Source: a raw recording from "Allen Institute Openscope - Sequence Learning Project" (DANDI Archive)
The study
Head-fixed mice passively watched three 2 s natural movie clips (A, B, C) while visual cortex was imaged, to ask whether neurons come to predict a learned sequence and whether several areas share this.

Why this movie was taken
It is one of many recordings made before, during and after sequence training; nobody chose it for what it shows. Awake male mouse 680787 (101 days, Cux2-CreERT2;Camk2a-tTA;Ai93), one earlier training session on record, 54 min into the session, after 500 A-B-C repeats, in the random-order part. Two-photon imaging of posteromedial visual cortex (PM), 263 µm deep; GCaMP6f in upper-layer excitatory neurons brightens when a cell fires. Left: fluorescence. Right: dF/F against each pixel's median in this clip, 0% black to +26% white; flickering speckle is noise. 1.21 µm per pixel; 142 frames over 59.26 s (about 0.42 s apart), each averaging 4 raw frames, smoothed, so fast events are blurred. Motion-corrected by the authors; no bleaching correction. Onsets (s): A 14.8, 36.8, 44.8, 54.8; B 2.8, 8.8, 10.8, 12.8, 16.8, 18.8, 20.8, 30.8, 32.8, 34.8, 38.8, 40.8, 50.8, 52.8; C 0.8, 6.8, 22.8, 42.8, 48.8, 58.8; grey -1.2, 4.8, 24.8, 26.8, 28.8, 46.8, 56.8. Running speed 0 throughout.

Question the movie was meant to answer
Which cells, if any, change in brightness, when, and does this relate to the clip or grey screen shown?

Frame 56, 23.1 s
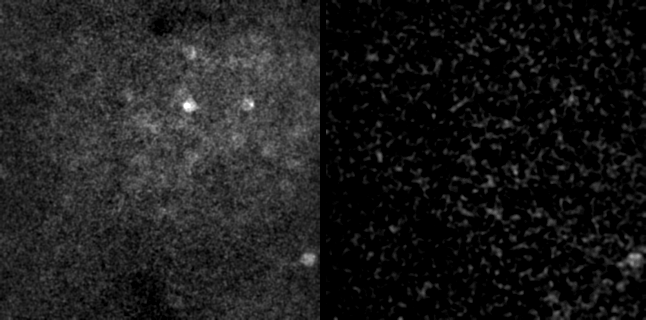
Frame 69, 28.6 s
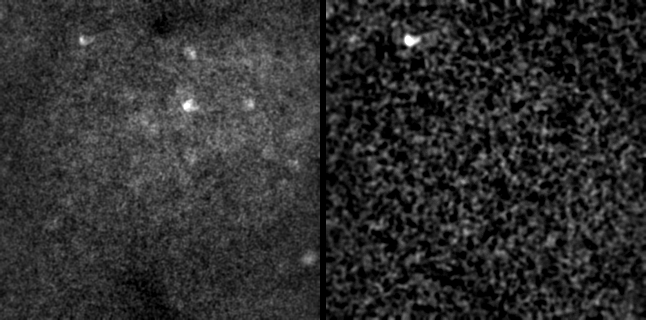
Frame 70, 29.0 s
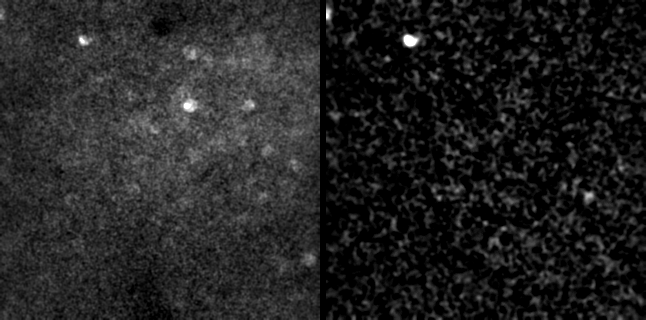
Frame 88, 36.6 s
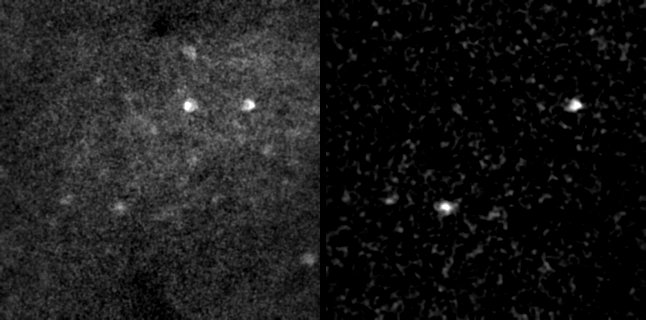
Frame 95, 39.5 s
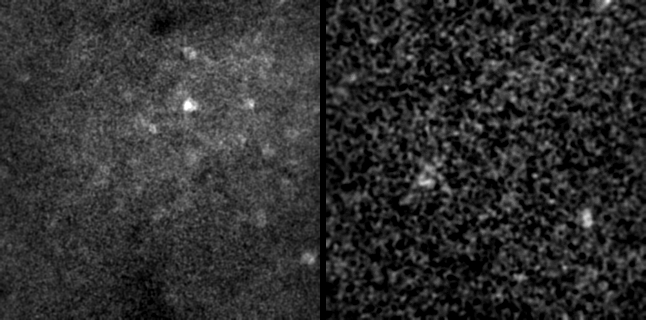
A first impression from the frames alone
The bout-firing neuron starts firing only when B repeats B, never in the first B of a run. The notes call its onsets scattered in B, but sorting by the preceding clip shows a pattern. It is active in repeated Bs starting at 18.8, 20.8, 32.8, 34.8 and 40.8 s (5 of 8 repeats). No rise is recorded in the six Bs that follow C, A or grey (2.8, 8.8, 16.8, 30.8, 38.8, 50.8 s). After A-B-C training, B followed by B breaks the learned order, so a mismatch signal is possible. Facilitation across repeats or a slow internal state are simpler alternatives. These are only three bouts, so the showings are not independent, and the pattern was found after the fact. The rise at 18.9 s is so close to the switch that it may have begun in the first B. Firing through C to 45.0 s and the weak rise in A at 46.2 s do not fit a pure repeat signal.

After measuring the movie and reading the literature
Repeat-only firing fails when the cell is re-found
A visual-cortex neuron that seemed to fire only when a film clip was shown twice running gave just three separate bursts, and nine days later what is almost certainly the same neuron fired in three of six first showings and not in the only repeat, so patchy firing is more likely than a repetition or surprise signal, though the later session did not follow training.

The tests that would decide this are missing: many matched B-after-B trials, A-A and C-C repeats, pupil size, and the same cell before training and again straight after it. The one retest available came out against the claim.

The first reader saw a real pattern in one cell. A ring-shaped soma in area PM, beside the brightest cell, crosses 3 sd in 5 of 8 Bs that follow a B and in 0 of 6 that do not. The brightening is soma-shaped and holds across apertures and neuropil weights. Display clipping hides peak height, not timing. Frame averaging matters more: moving the time stamps 0.2 s earlier puts the first rise in a first B, giving 1 of 6.

The pattern is thin. It rests on three bouts in a 59 s excerpt. Three bouts dropped at random all begin in repeated B in 1.75% of draws, and a circular shift gives p 0.04, before any allowance for choosing cell and sorting after looking. Three of 18 active cells pass that screen for B, but so do 3 of 18 for grey repeats.

A mismatch account fits poorly. Four of the six first Bs follow C or grey, so they also break the trained order, and they are silent. The cell fires strongly through C after B, a trained transition. Between 16.8 and 46.8 s it averages 13.6% in repeated B, but also 12.4% in C and 10.2% in A; first Bs in that period do stay at baseline, which counts against my reading.

Nine days later the same field was imaged; the patch around this soma matches at r 0.92. There the cell exceeds 3 sd in 3 of 6 first Bs, one of them clear and isolated (34.8 s, 8.4 sd), one weak and one following firing in A, and in 0 of 1 repeats. So 'never in a first B' is not a lasting property of the cell. That session did not follow training, so a repeat effect limited to the post-training state remains possible.

I considered two mechanisms and neither is shown. Rises seem to come late in clip B in both sessions, but after correction p is 0.70, 0.11 and, combined, 0.067. Co-activity with the other cells is weak (r 0.19, p 0.077). What is left is unreliable firing grouped by chance or by slow gain change. Sparse movie responses with unstable gain are published for V1 (PMC8397750); elevated firing to a held B after ABCD training (PMC10849505) and sensitizing cells (PMC8873261) are published too. The record reports no such cell, and no paper on this dataset was found. Verdict: pattern partly confirmed in one cell; repeat or mismatch meaning not supported.

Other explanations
1. Mismatch signal after A-B-C training (about 4%). For: B-B never occurs in training. Against: 4 of 6 first Bs (2.8, 8.8, 50.8 s after C; 30.8 s after grey) also break the trained order and are silent; 3 of 8 repeats are silent; it fires through C after B at 42.8 s, a trained transition. Untested: the same cell before training.
2. Facilitation across repeats (about 13%). For: in 2 of 3 three-B runs the first B is below 3 sd and later Bs are not; in the 30.8 s run the maxima climb 1.9, 4.1, 9.5 sd. Against: 2 of 5 multi-B runs (8.8 and 50.8 s) show nothing above 3 sd; in the 16.8 s run the second B is already maximal; day 110 shows the reverse (3 of 6 first, 0 of 1 repeat). A form limited to the post-training state is not excluded.
3. Artefact (about 3%). Motion, focus or neuropil: the rise is soma-shaped, the bright neighbour's centroid sd is about 0.3 px, all apertures agree. Averaging four raw frames and display clipping cannot create the bouts; averaging can only misplace an onset by one frame, which changes 0 of 6 to 1 of 6 first Bs. The 59 s excerpt is the larger risk: it may by itself produce the apparent rule from 3 bouts (counted under the main explanation).
4. A different cell on day 110 (about 5%, affecting the retest only). Against: patch r 0.92, same ring shape and neighbours.

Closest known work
Nearest to my reading, PMC8397750 (passages opened): mouse V1 L2/3, natural movies; single cells fire in brief episodes, precise in time but unstable in gain. Same: sparse episodes, variable gain. Differs: V1, many trials, variability over weeks.
Nearest to the first reader's claim, PMC10849505 (passages opened): V1 L2/3, trained ABCD gratings tested with ABBD; after training B cells stay elevated when B is held over, and no separate class of error cells was clearly found. Differs: V1, 250 ms gratings, before/after design.
PMC8873261 (passages opened): V1 pyramidal cells either depress or sensitize over seconds of high contrast; precedent for facilitation, not clip repeats.
PMC8397766, PMC9481246, PMC9981605, PMC10860604: abstracts seen in searches only, not opened.
Left as new: nothing established; a PM example of variable movie responses in one cell.

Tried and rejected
Population repeat preference in the main movie: 3 of 18 active cells at p<0.05 for repeated B, including this one, against about 1 expected; median difference 0.15%, 56% positive. The other two, at (199,214) and (207,122), fire in a few brief events. This mildly favours a repeat effect, but the same screen gives 3 of 18 for grey repeats too. Clip B in general as driver: p 0.24 and 0.26. Whole-field brightness: r 0.18. Late-B locking: does not survive correction. Population state: r 0.19, p 0.077. Positive control: the soma at (77,24) exceeds 3 sd in 5 of 6 first Bs and 5 of 8 repeats in the same movie, peaking 0.85-1.24 s into B, so first-B responses are detectable; it is silent at 50.8 and 52.8 s. Matching to rec_16014776 failed as expected for another area.

